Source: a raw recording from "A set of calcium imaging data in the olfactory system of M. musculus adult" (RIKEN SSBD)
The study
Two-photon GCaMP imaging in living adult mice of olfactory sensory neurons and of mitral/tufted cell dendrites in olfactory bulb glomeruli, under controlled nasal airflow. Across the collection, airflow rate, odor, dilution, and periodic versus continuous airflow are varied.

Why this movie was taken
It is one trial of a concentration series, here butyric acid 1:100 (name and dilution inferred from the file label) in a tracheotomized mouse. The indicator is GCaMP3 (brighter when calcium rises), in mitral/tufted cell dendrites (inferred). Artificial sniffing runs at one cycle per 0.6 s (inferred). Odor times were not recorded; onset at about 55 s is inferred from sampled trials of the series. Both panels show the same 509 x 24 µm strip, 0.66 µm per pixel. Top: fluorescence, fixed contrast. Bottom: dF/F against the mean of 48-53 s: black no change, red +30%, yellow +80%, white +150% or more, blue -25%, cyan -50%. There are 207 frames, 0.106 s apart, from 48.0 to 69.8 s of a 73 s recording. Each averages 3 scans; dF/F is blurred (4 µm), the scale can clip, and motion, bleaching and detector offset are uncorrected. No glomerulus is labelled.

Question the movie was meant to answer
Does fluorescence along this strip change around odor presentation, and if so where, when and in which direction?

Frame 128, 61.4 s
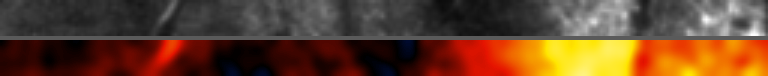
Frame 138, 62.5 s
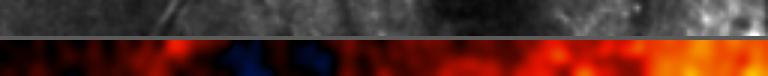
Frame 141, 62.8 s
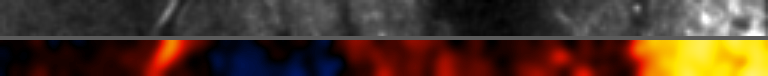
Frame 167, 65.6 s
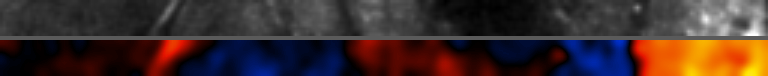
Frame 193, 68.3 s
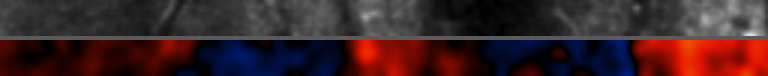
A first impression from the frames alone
The bright end becomes more active when its neighbour's odor drive collapses, then decays over seconds. Frames: during steady odor the bright end cycles between about 25% and 65-70%. As the tuft beyond the gap falls from about 135% to near baseline between 61.8 and 63.3 s, the bright end's peaks rise to about 90% and its troughs to about 60%, then both wane, with residual excitation at 69.8 s. The opposite directions across a narrow border argue against shared brightness or simple scatter. Established: glomerular interneurons can mediate lateral and presynaptic inhibition. Inference: release from inhibition driven by the neighbour is plausible, but so are an off-response of sensory axons, a receptor preferring the falling concentration, or recovery from depolarization block or adaptation.

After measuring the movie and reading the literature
One glomerulus brightens further when odor ends
In one trial, when a butyric-acid pulse appeared to end, an already active patch of a mouse's olfactory bulb became more active for about two seconds and then faded while the patch beside it went quiet, but whether the neighbour caused this was not tested.

The causal test could not be run, so it comes first: no butyric-acid trial that spares the neighbour, no sensory-axon imaging, no blank and no recorded odor time were available. What follows is one odor end in one trial.

The right-hand end of the strip, probably a glomerulus of mitral/tufted dendrites, is excited by butyric acid and pulses with every artificial sniff. Its sniff average holds at 69%, then runs 84, 106, 113, 108, 98, 86, 75, 70% over the sniffs around and after 62 s, while the neighbouring tuft runs from 204% through 128 and 26 to below zero. Peaks reach 135% and troughs 84%. The reader's description holds, at somewhat larger percentages because of how the display floor is treated. The change is a raised floor; the swing per sniff does not grow.

Processing did not make it. The colour panel agrees, any plausible floor keeps the direction, frame-rate aliasing shifts troughs by only two points, and saturation and motion are too small. Tuft light scattering into the region would have produced a fall.

Is the neighbour responsible? The evidence is split. Other regions also change: one about 140 µm from the tuft rises from 1% to 29%, and a thin process about 280 µm away rises weakly. In two of two Hex trials, regions rebound at odor end although the tuft was never driven. Release at odor end is therefore common in this field. But those other regions lag by one to two sniffs, whereas the bright end moves in the tuft's own sniff, and the bright end does not rebound in either Hex trial (0 of 2). It also slipped from 87% to 69% as the tuft switched on. Each of these points is also expected from odor identity, adaptation, or shared timing of the falling odor.

I favour, at about 55%, a slowly decaying butyric drive uncovered as shared inhibition or the patch's own overdrive eases, with about 22% for the neighbour specifically. Nothing here measures inhibition or sensory input.

The nearest opened paper found OFF responses in 2% of responding glomerular regions. Related work reports cells preferring falling concentration, slow glutamate decay and smaller responses at higher concentration. Lateral inhibition is reported as sparse and not tied to distance. What remains is the rise on top of an ongoing response beside a silencing neighbour. The source paper, which could not be read, may plot it.

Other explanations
1. Release from inhibition specifically by the neighbour tuft (about 22%). For: bright end and tuft depart in the same sniff while other regions follow later; bright end slips from 87% to 69% as the tuft switches on; no rebound in 0 of 2 trials with the tuft undriven. Against: same-sniff change is also expected from the shared odor; the slip fits adaptation; Hex changes odor too; the 108% peak at 61.54 s precedes the tuft's reduced 231% peak at 61.75 s, though on one sniff only.
2. Sensory-axon off-response, or a receptor preferring the falling concentration, alone (about 18%). For: long tail. Against: no direct test; no input imaging.
3. Motion, focus, saturation, scatter, averaging or display (about 3%). Against; scattered tuft light would lower the bright end at odor end.
4. Sniff-rate or airflow change at valve closure (about 2%). Period 0.603 s before and 0.597 s after; pressure cannot be excluded without a blank.

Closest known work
Nearest, passages opened: PMC3578271. Two-photon calcium imaging of juxtaglomerular neurons and glomerular regions; 2% of 91 responding glomerular regions gave OFF responses. Same: calcium rise locked to odor end in glomeruli. Left as new: here it is in (inferred) mitral/tufted dendrites, on top of an ongoing ON response, as a raised floor between artificial sniffs, next to a glomerulus going silent. That is one trial.
PMC6397952 (passages opened): some mitral/tufted cells respond to concentration decrements. Spikes, concentration steps.
PMC8059884 (passages opened): glutamate onto mitral/tufted dendrites can return slowly to baseline after odor; little evidence for lateral inhibition behind suppression. No odor-end rise in the passages read.
PMC6367436 (passages opened): strong lateral inhibition scarce and not dependent on distance up to 1 mm, so adjacency proves little.
PMC11908152 (passages opened): many mitral/tufted glomeruli respond less at higher concentration, attributed to inhibition; it would predict a rise as odor falls. No odor-end result in the passages read.
Patterson 2013 (PMC3761593, not readable) and Matsumoto 2009 are leads only.

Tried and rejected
- My own earlier wording that distant patches change 'at the same moment': rejected; they lag by one to two sniffs.
- Saturation, motion, repeated frames, display floor, colour scaling and frame-rate aliasing: do not explain it.
- Light spill from the neighbour: wrong sign.
- Larger sniff bursts: rejected.
- Phase shift between during and after odor as a mechanism test: inconclusive, under half a frame.
- Order within one sniff: inconclusive.
- Deep troughs as a mark of the tuft's inhibition: rejected, present in Hex with the tuft suppressed.
- A guessed sister file: unavailable.

